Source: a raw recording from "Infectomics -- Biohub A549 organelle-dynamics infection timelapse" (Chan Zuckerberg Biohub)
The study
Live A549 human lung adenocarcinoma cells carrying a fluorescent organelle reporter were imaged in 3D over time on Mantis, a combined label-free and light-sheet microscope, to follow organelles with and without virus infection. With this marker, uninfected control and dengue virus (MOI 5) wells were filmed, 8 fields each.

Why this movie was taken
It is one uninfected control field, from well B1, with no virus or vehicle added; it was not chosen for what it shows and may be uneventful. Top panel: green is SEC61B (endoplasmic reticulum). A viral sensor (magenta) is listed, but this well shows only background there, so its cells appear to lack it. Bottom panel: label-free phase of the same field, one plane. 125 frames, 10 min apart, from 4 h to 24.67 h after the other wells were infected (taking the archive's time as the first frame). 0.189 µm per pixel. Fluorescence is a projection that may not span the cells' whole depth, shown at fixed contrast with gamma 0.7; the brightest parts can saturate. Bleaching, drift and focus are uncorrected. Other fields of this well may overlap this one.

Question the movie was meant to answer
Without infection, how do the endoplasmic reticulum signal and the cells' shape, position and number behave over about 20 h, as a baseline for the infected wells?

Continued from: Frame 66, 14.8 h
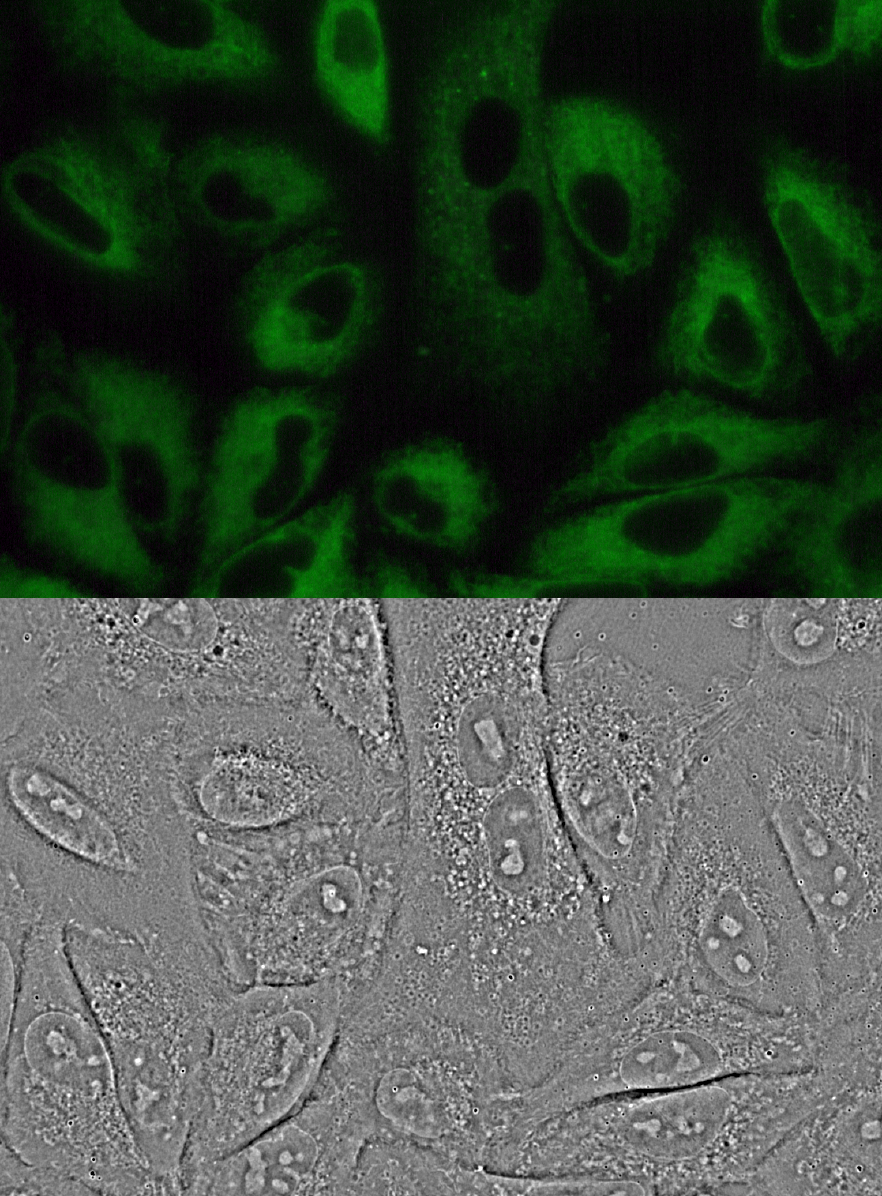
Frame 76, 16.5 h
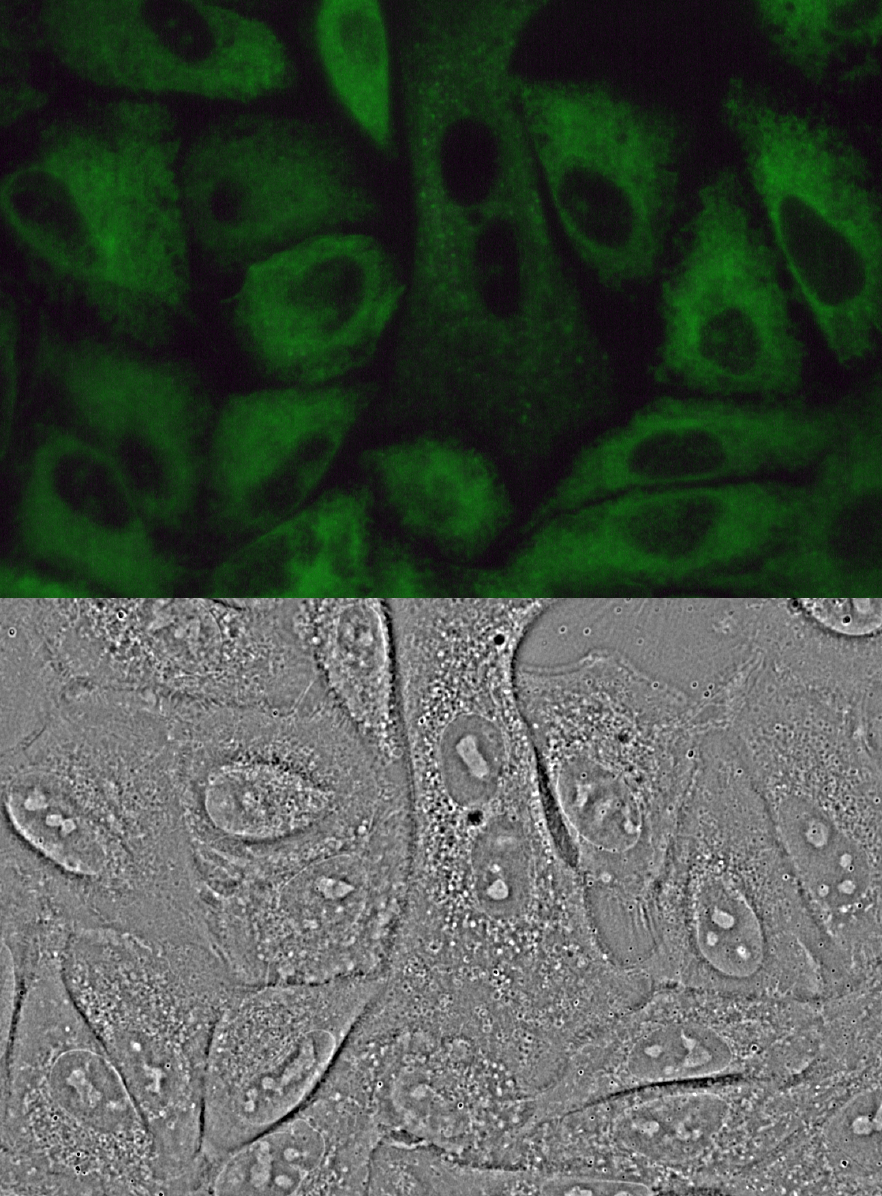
The cells keep migrating and reshaping, and still none visibly divides or dies. The top-right cell crawls almost out of the field, its nucleus and ER going together and its rear edge steepening while its neighbours stay put; this lowers the count here without cell death. The cell with the waisted nucleus pushes a pointed corner toward the central cell. Its nucleus tilts along the cell's longer diagonal but keeps its waist, with an ER fold lying in the hollow, so cytoskeletal forces probably turn the nucleus faster than they reshape it.

The thickened cell above the left pair stays a steep-edged, granular oval. SEC61B leaves only a small gap within it, so much of its nucleus probably lies outside the sampled depth rather than being squeezed away. The brighter left-pair cell, beneath it, gains streaky ER along its upper flank from about 15.2 h, beside ridges in phase, perhaps membrane folds containing ER.

A dark round body, probably a vacuole, appears between the central cell's nuclei at 16.5 h. The ER spreading and hazy nuclei across the field after 16.0 h fit a lower fluorescence plane.

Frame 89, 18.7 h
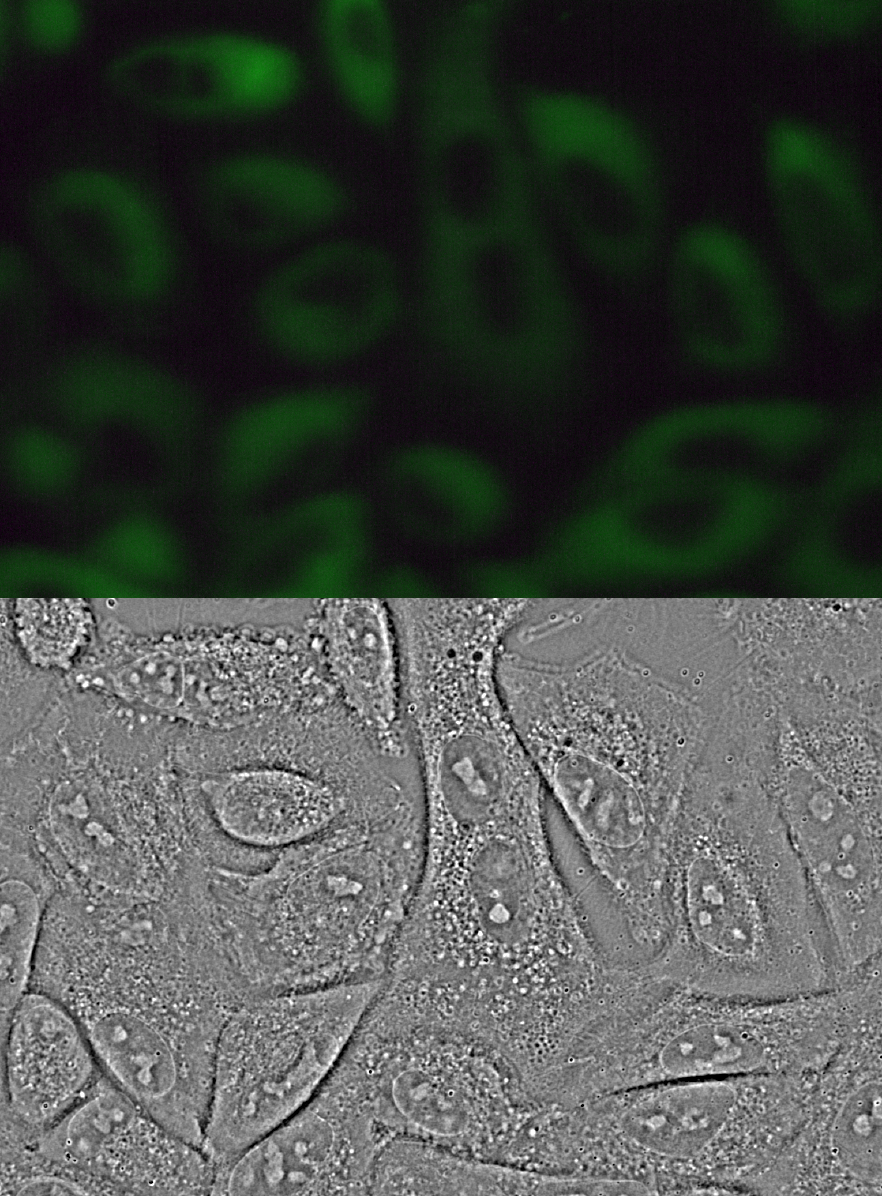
Two more cells divide, in quick succession, so mitosis continues in this uninfected layer. The cell at the top left pulls in by 16.7 h and balls up at 16.8 h around an irregular ER-free space, probably holding its condensed chromosomes. It splits in a burst of large blebs from 17.3 h, and by 17.7 h has become daughters joined by a thin ER strand, probably their bridge. One re-spreads, and by 18.2 h an envelope bar divides its nuclear space, again linking division to lobed nuclei. Its sister stays small, round and rough through 18.7 h; slow spreading, unequal division or early damage could explain this.

The lower-left cell's nucleus is deeply indented at 17.2 h and its outline is lost by 17.3 h as it enters mitosis. It is round with a plate-like ER gap at 17.5 h; by 17.7 h two rounded daughters hold parallel bars in phase, probably separated chromosomes, and by 18.3 h ER-free nuclei have reformed.

A reporter-positive clump lies over different cells in each frame from 17.0 to 17.5 h, so it is drifting cell debris. It is about as bright as the brightest ER at 4.0 h, unlike the resident cells now, as if it had been spared their bleaching. The central cell's dark body disappears after 17.8 h. The final SEC61B blur is defocus, since phase stays sharp.

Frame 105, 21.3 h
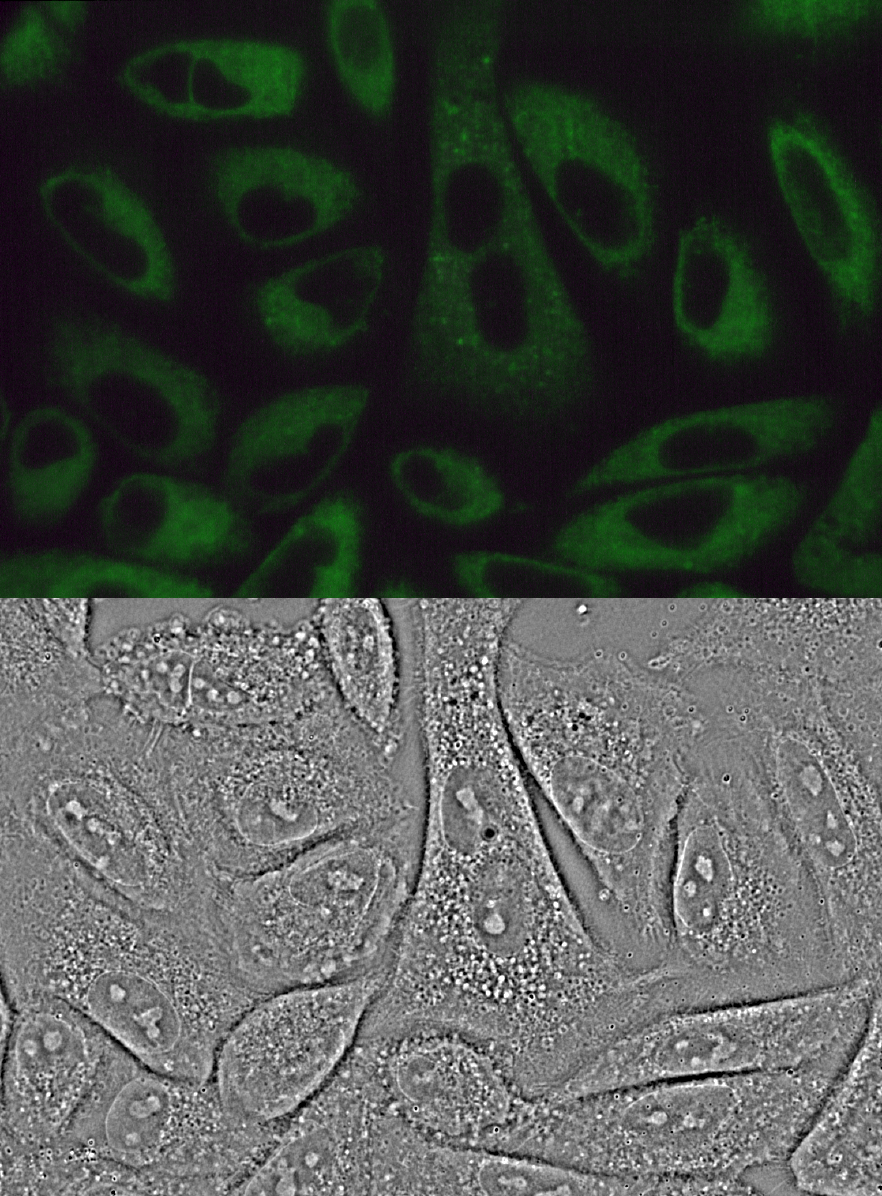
Most of the layer stays in interphase while the recent divisions resolve, but at the lower-right edge another cell starts to round. Its nucleus is clear at 21.0 h; by 21.3 h it has pulled in to a steep edge and its nuclear outline is no longer clear, so it is probably entering mitosis. Sharp SEC61B signal from 19.2 h confirms that the last blur was optical. The top-left daughter keeps a thin envelope bar across its nucleus in both channels through 21.3 h, so partitioning lasts about three hours. Its small, rough sister drops from view, but by 21.3 h a flatter, granular, reporter-positive cell occupies that corner. If this is the sister, slow re-spreading fits better than damage.

The lower-left daughters instead have single, rounded nuclei with clear nucleoli and ER massed to one side, so division does not always leave a lobed nucleus. The thickened cell above the left pair loses its steep outline from about 19.5 h as a broader, notched nucleus comes into view, so its contraction was reversible.

Above these daughters, a lens-shaped cell withdraws its lower tip and turns granular in phase; its nuclear gap remains, so this may be tail retraction or early rounding. Bright puncta in the binucleate cell also show in the viral-sensor channel, which this well should leave empty. Autofluorescent lysosomes or similar granules therefore explain many of them better than compact ER. No cell visibly dies.

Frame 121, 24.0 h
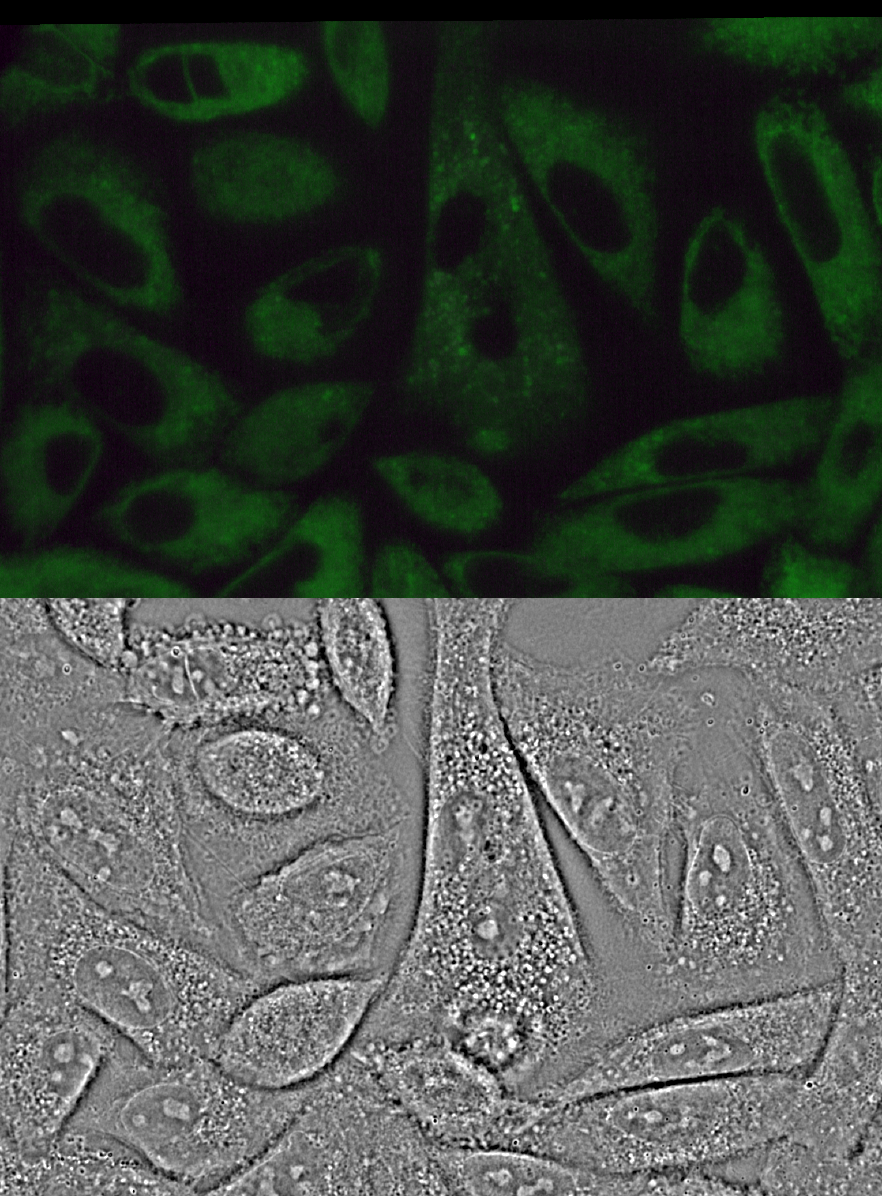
The cell rounding at the lower-right edge divides. At 21.5 h it is a ball around an ER-free centre, at 21.7 h a rough body with no ER gap, and by 22.0 h a flattening daughter holds a small, ER-ringed nucleus beside a second steep-edged body cut by the field edge, probably its sister. Segregation itself is hidden, but the sequence and speed match the earlier divisions.

Two other cells stay thick without clearly dividing. The cell below the daughter with the partitioned nucleus, which had flattened by about 21 h, contracts again from 21.8 h into a steep-edged lens. Its nuclear gap shrinks and is gone from SEC61B by 24.0 h, as granules hide its nucleoli in phase. Early mitosis is possible, but a similar contraction earlier passed without division, and the nucleus may simply lie outside the sampled depth. The lens-shaped cell I suspected of early rounding has kept that form for over two and a half hours, so contraction after tail retraction now fits better.

A rough cluster appears at the binucleate cell's lower end by 21.7 h. It carries bright SEC61B signal through 22.2 h, then dwindles to a faint patch while staying put. Reporter-positive debris that has stuck, perhaps being engulfed, is likeliest; local blebbing or ruffling is an alternative. The cell beneath keeps both nuclei and its ER.

The top-left daughter's envelope bar persists almost six hours after it was first clear. No resident cell visibly dies.

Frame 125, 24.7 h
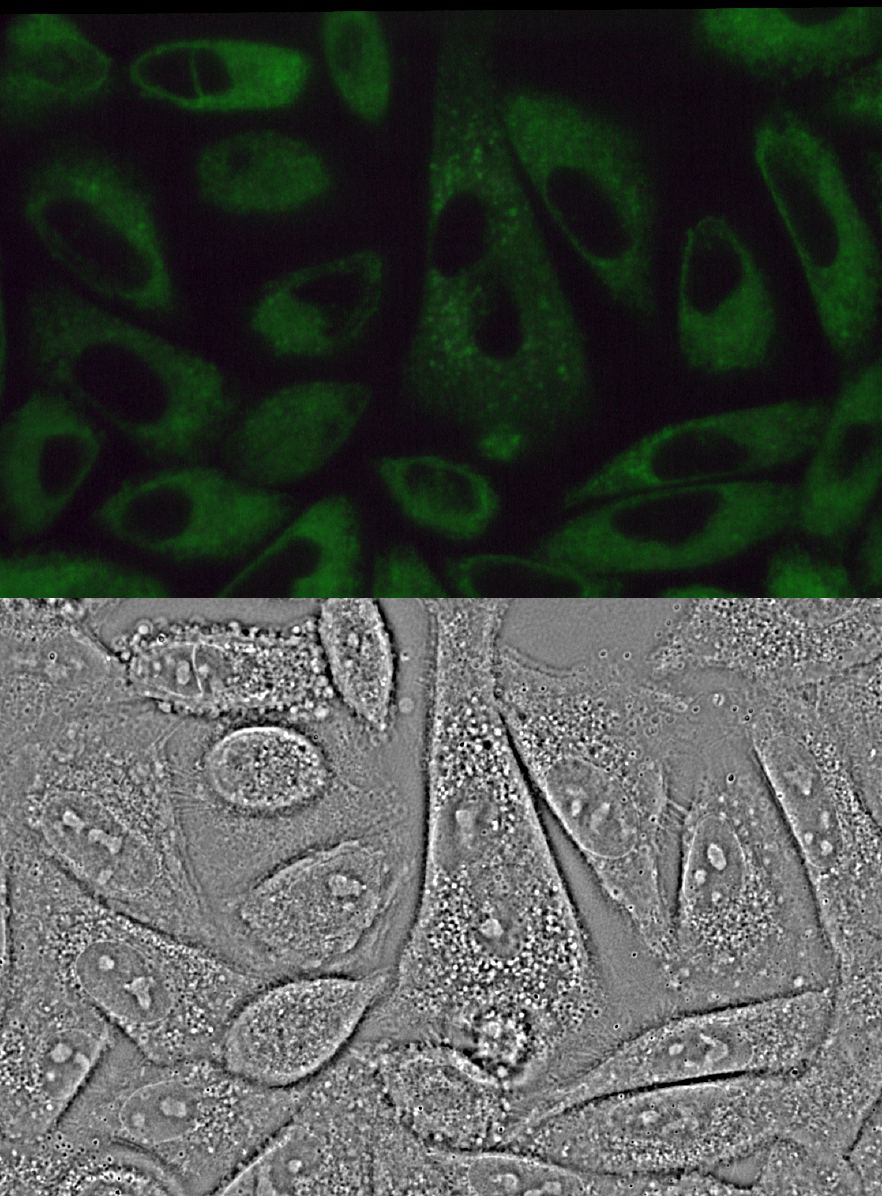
The layer ends the movie in interphase, with no further division or visible death. The cell below the partitioned daughter draws into a smoother, steep-edged oval, with fine strands beside it that are probably retraction fibres. A nucleolus-like body and a faint SEC61B gap are visible again by 24.7 h, which weakens the early-mitosis reading and favours a nucleus displaced in depth. The other lens-shaped cell also stays contracted without dividing.

The partitioned daughter keeps its envelope bar, and round knobs cover its margin throughout. These are probably cortical blebs, driven by contractility or early stress; its ER and nucleus remain intact, so death is not evident. The cluster at the binucleate cell's lower end stays put as its SEC61B patch sharpens again, so its earlier dwindling may have been partly focus. The 24.3 h blur is defocus.

This uninfected baseline therefore includes continual ER remodelling, reversible and lasting nuclear folds, migration, and five divisions, one of them largely cut off by the field edge.

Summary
SEC61B marks ER membrane, which is continuous with the nuclear envelope, so it reports both ER layout and nuclear folding. At 4.0 h the A549 cells form a flat, nearly continuous layer with lacy ER edges and many lobed nuclei. They crawl, ruffle and turn their nuclei throughout, carrying the ER with them. Vacuoles, probably macropinosomes, displace it locally (4.7 h, 10.5–10.7 h).

Five cells divide. One is seen throughout (6.3–6.8 h): its ER stays intact, splits between the daughters and surrounds lobed nuclei, which later become smoother. The triangular cell divides at 10.8–11.3 h, two more at 16.7–18.3 h, and one at the lower-right edge, partly out of view, at 21.3–22.0 h.

From about 13 h several cells narrow and thicken, opening thin bare gaps beside the binucleate cell, probably as contractility outweighs spreading. At 24.7 h many nuclei are smooth-edged, although one keeps an envelope bar and its cell's margin is covered in knobs, probably blebs. No resident cell visibly dies, though debris drifts in.

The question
The movie answers this partly. ER organisation, shape and position are clear: interphase cells keep a connected-looking ER around their nuclei, but its spread follows cell shape (4.0, 14.8, 24.7 h). Mean SEC61B signal over the field halves by 8.3 h and ends near a quarter of its starting value; two other uninfected fields, one in another well, fall to the same fraction. Bleaching is the likeliest cause, and debris drifting through at 17.0–17.5 h as bright as ER at the start supports it. Lower expression, thickness and focus are not excluded, so ER amount has no reliable baseline. Roughly 20 cells occupy the field at both ends; divisions add cells while others cross its borders, so growth rate is unmeasured. Late thickening and blebbing could reflect imaging stress, so infected wells need time-matched comparison. One field cannot show variation between fields.

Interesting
1. Mitosis leaves nuclei with different envelopes: lobed in the 6.8 h daughters, barred in one top-left daughter (18.2–24.7 h), rounded in the lower-left pair. Uneven chromosome gathering or trapped ER could explain this; in other human cells, ER membranes can ensheath misaligned chromosomes and promote their missegregation [PMC9066052]. The shapes are clear, the cause uncertain. Imaging chromatin and lamin in 3D through mitosis would test it.

2. The binucleate cell gains refractile granules (bright phase spots in the same area rise about 2.5-fold, mostly after 13 h) and later puncta in the SEC61B channel. Many of these also show in the viral-sensor channel, which its neighbours' ER does not, so autofluorescent material, perhaps in lysosomes or lamellar bodies, fits better than ER. Bleaching of the reporter could help unmask it. LAMP1 and lipid-droplet markers, plus reporter-free controls, would identify the granules.

3. Some cells contract without visible death, leaving two steep-edged lenses at 24.7 h. One had thickened at 14.8–19 h, flattened by 21 h and thickened again, so contraction can reverse. Light damage, medium depletion or normal loss of spreading could cause this. I am confident of the contraction, not its cause. Unilluminated wells, reduced light dose and fresh medium would distinguish these; a myosin inhibitor would test contractility.

